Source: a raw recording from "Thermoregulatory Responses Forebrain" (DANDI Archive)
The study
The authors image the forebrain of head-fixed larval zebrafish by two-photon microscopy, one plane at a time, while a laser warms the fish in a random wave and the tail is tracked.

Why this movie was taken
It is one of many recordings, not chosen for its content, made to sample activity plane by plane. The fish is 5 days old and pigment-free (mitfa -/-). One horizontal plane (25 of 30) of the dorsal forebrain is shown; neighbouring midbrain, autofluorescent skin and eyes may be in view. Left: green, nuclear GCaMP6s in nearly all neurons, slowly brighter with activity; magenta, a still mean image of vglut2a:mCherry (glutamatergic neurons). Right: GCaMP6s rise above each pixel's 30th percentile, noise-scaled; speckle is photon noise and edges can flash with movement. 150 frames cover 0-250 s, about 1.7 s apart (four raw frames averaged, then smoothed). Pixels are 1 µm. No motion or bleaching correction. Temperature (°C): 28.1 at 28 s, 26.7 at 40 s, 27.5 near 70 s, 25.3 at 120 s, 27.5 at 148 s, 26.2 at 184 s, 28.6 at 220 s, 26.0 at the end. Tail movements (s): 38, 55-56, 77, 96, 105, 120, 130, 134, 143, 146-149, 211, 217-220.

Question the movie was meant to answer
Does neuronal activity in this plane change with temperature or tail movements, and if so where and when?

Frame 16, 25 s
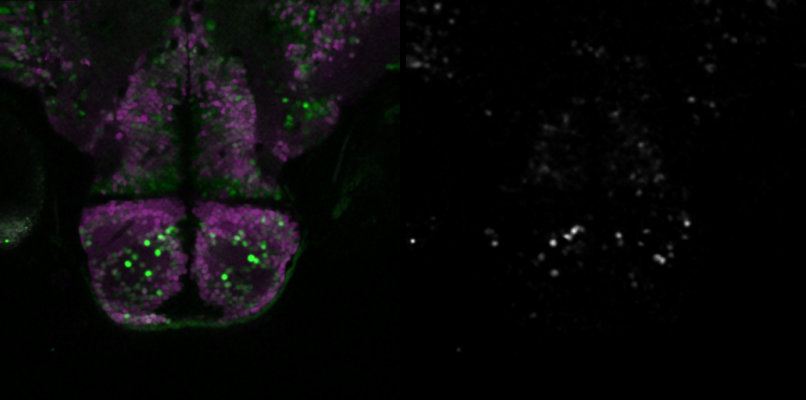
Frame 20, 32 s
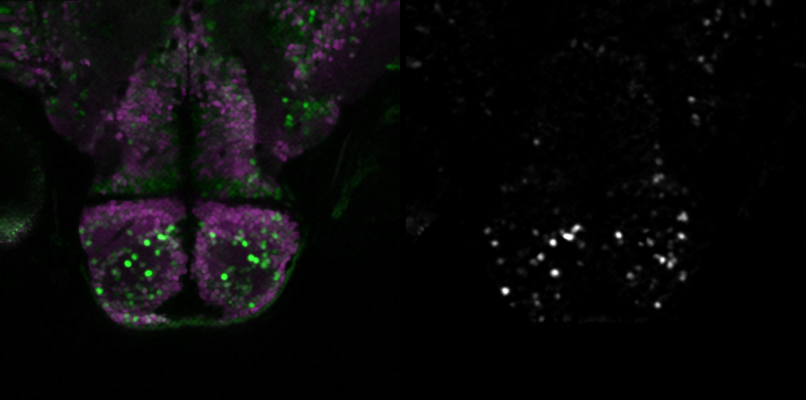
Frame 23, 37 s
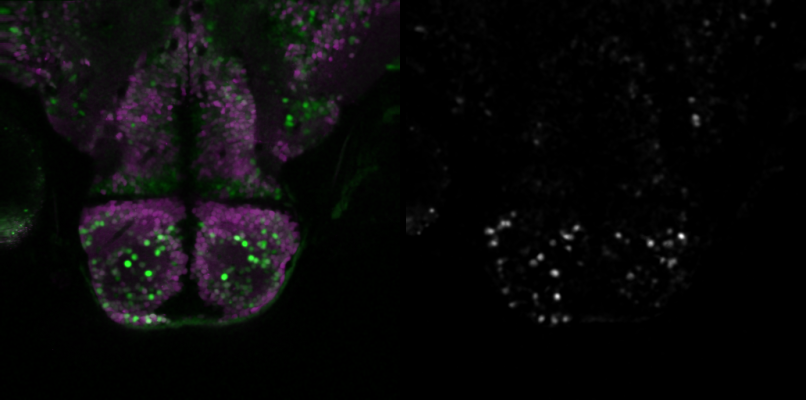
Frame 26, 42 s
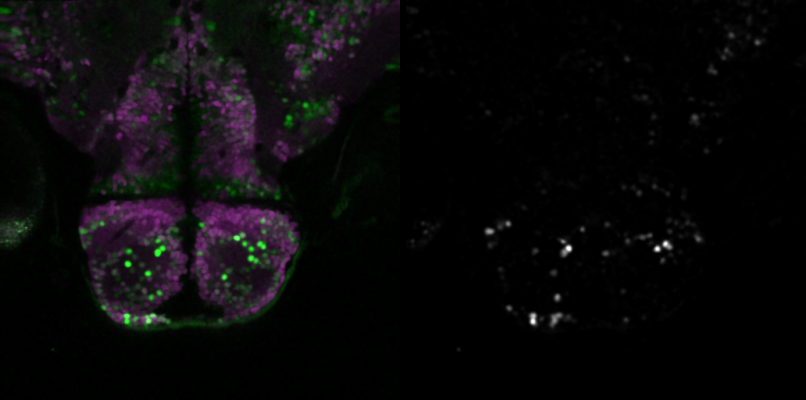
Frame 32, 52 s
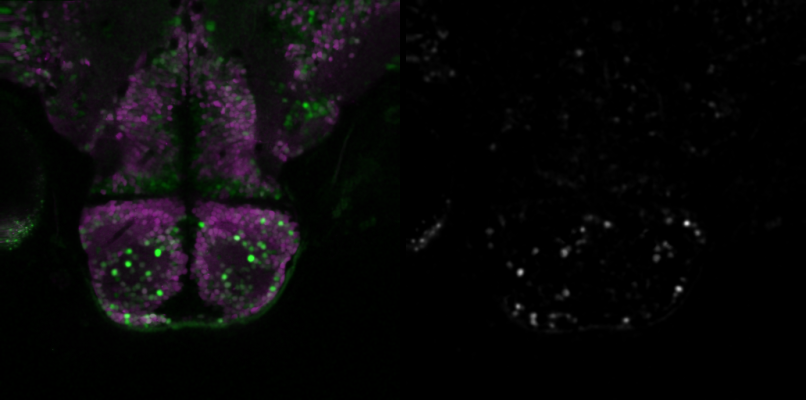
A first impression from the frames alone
A core neuron lags the warm-phase row on the way up and outlasts it on the way down, a loop that a simple focus shift would not produce. Seen: the order repeats over several warm phases. At 25-29 s the row is brighter than the core nucleus. By 32-37 s the row is fading while the core nucleus stays bright. At 143 s the full row is intense and the core nucleus dim; by 149 s it is intense while lateral row members have faded. At 195-213 s the row is bright and the core nucleus weak. By 220-225 s the core nucleus is intense as the row slips, and at 228 s it remains after the row has largely gone. Inference: if one depth shift set both signals, each depth should give one fixed ratio. The two ratios suggest real dynamics, such as a neuron integrating warmth or inheriting delayed drive from row-like cells. Caveat: tilt with its own hysteresis, or the 146-149 and 217-220 s bouts, could also delay it. The 32-35 s case has no swimming before it.

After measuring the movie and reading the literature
One forebrain warmth cell trails its neighbours
In one young zebrafish, a forebrain nerve cell that brightens with warming changed later than a nearby group of three cells in 9 of 11 rises and falls, by about 1.5 seconds on average, but the delay is concentrated in three strong warm phases and swimming or slow indicator behaviour could cause it.

Two limits come first. The lag is one core nucleus against three row cells in one fish, and the test that should separate it from swimming and depth together does not: with frames within 10 s after bouts removed and depth held fixed, it is no longer above chance (0.21 v 0.40, 78 frames). The direct loop-area test is also not significant. The unaveraged frames and neighbouring planes needed to settle it were not supplied.

What is seen is a tendency for the core to be late. In unclipped rim pixels it follows the row in 9 of 11 rises and falls, by more than 1 s in 6 of 11, with a mean of 1.5 s (sign-flip p 0.011). All five falls are late; two of six rises are not. The low-pass relation is strong in 3 of 5 warm phases and absent in the two weak ones. The first reader's order holds in the strong phases, but display clipping roughly doubled the two large delays (6-7 s clipped, 3-4 s unclipped), and the core was not really weak at 195-213 s.

The inference that no simple focus shift explains the loop is partly supported. The plane does shift: skin, eye and brain texture move together and trail temperature by about 5 s. A single skin score predicts another nucleus well but not the core, and no depth model predicts the core/row ratio. The lag survives every depth set tried without bout exclusion. Yet several depth components together predict the core partly (R2 0.59), and depth improves the row's temperature model, so depth contributes and a local tilt remains possible.

Averaging four frames and 1-2-1 smoothing blur all cells alike and should not create an order between them, but they make lags under 1.7 s uncertain; clipping did change the size. The excerpt contains few strong warm phases, and two of the three with the lag include swimming.

The most likely reading is unequal response speed (about 60%), whether in firing or in slow nuclear indicator; the cause is untested. Such differences are ordinary: 58 of 306 ordered warm-cell pairs here, and 278 of 756, 125 of 380 and 46 of 182 in the three other fish opened, pass the same lag test. Within this lobe r1 lags r2, while r3, c3 and, across the midline, Rcore do not lag the row by that test.

The nearest paper opened, PMC10310322, is the dataset's own source. It already reports classes of temperature neurons with different timescales, slow ones enriched in the forebrain, and warns about the slow indicator. What is left is the order of these particular cells.

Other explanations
1. Swimming-related drive or movement, alone or with depth: about 20%. For: bouts at 143, 146-149, 211 and 217-220 s fall in two of the three phases that carry the lag, and the bout-excluded test with depth held fixed fails. Against: adding swim terms lowers cross-validated R2 for the core (0.66 to 0.55), and the core already outlasts the row by 37 s, before the 38 s bout. 2. Focus shift or local tilt alone: about 15%. For: skin, eye and brain texture shift together and trail temperature by 4.9 s; a four-component depth model predicts the core at R2 0.59 and the row at 0.37, and depth-matched frame pairs agree better than chance for the core (0.63 v 1.22), although those brain components also follow temperature and slow drift; adding depth improves the row's temperature model (0.60 to 0.72), so the row itself is partly depth-affected; core-row residual correlates -0.42 with the third brain component. Against: one skin score predicts Rcore (R2 0.77, quadratic) but not the core (-0.01 linear), the core/row ratio is not predicted by any depth model (all R2 below 0), the core centroid moves about 0.3 px over 32-52 s, and the lag test survives depth terms. 3. Display clipping alone: about 5%; it inflated the two large fall delays roughly twofold but does not remove them. 4. Cell-specific indicator kinetics: not separable, included in the 60%. 5. Drive inherited from the row: direction fits, no causal test.

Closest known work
PMC10310322 (opened, passages): nearest, and the source of this dataset. Same: temperature neurons differ in response timescale, with slow classes in the forebrain. Differs: population clusters; clusters 1 and 4 are rate-like, not simple low-pass. Left as new: only the order of this one core cell against these three row cells. PMC12151342 (opened, keyword passages): same laboratory, sensorimotor feedback in thermal stimuli; no matching result in the passages seen. PMC6586471 was opened from a recalled id and is unrelated. PMC10624821 (Drosophila thermosensory ON responses) was seen as a search result only.

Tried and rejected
Loop area as proof: not significant. Calling depth irrelevant: withdrawn, since multi-component depth predicts core and row partly. Calling swims excluded: withdrawn after the bout-excluded test. Two clean classes: r1 lags r2 by the same test (0.56 v 0.30), r3 has tau 3 s yet fails the lag test (0.10 v 0.42), c3 fails it (-0.02 v 0.39). Rcore as a repeat: fails it (0.23 v 0.42). The 140.9/151.0 s matched pair (row 0.55 and 0.54, skin score 0.23 and 0.54, core 0.18 and 0.73): suggestive only, since bouts at 143 and 146-149 s lie between. Not run: unaveraged raw frames and adjacent planes (not supplied). Ventral movies not opened, as they show another plane.

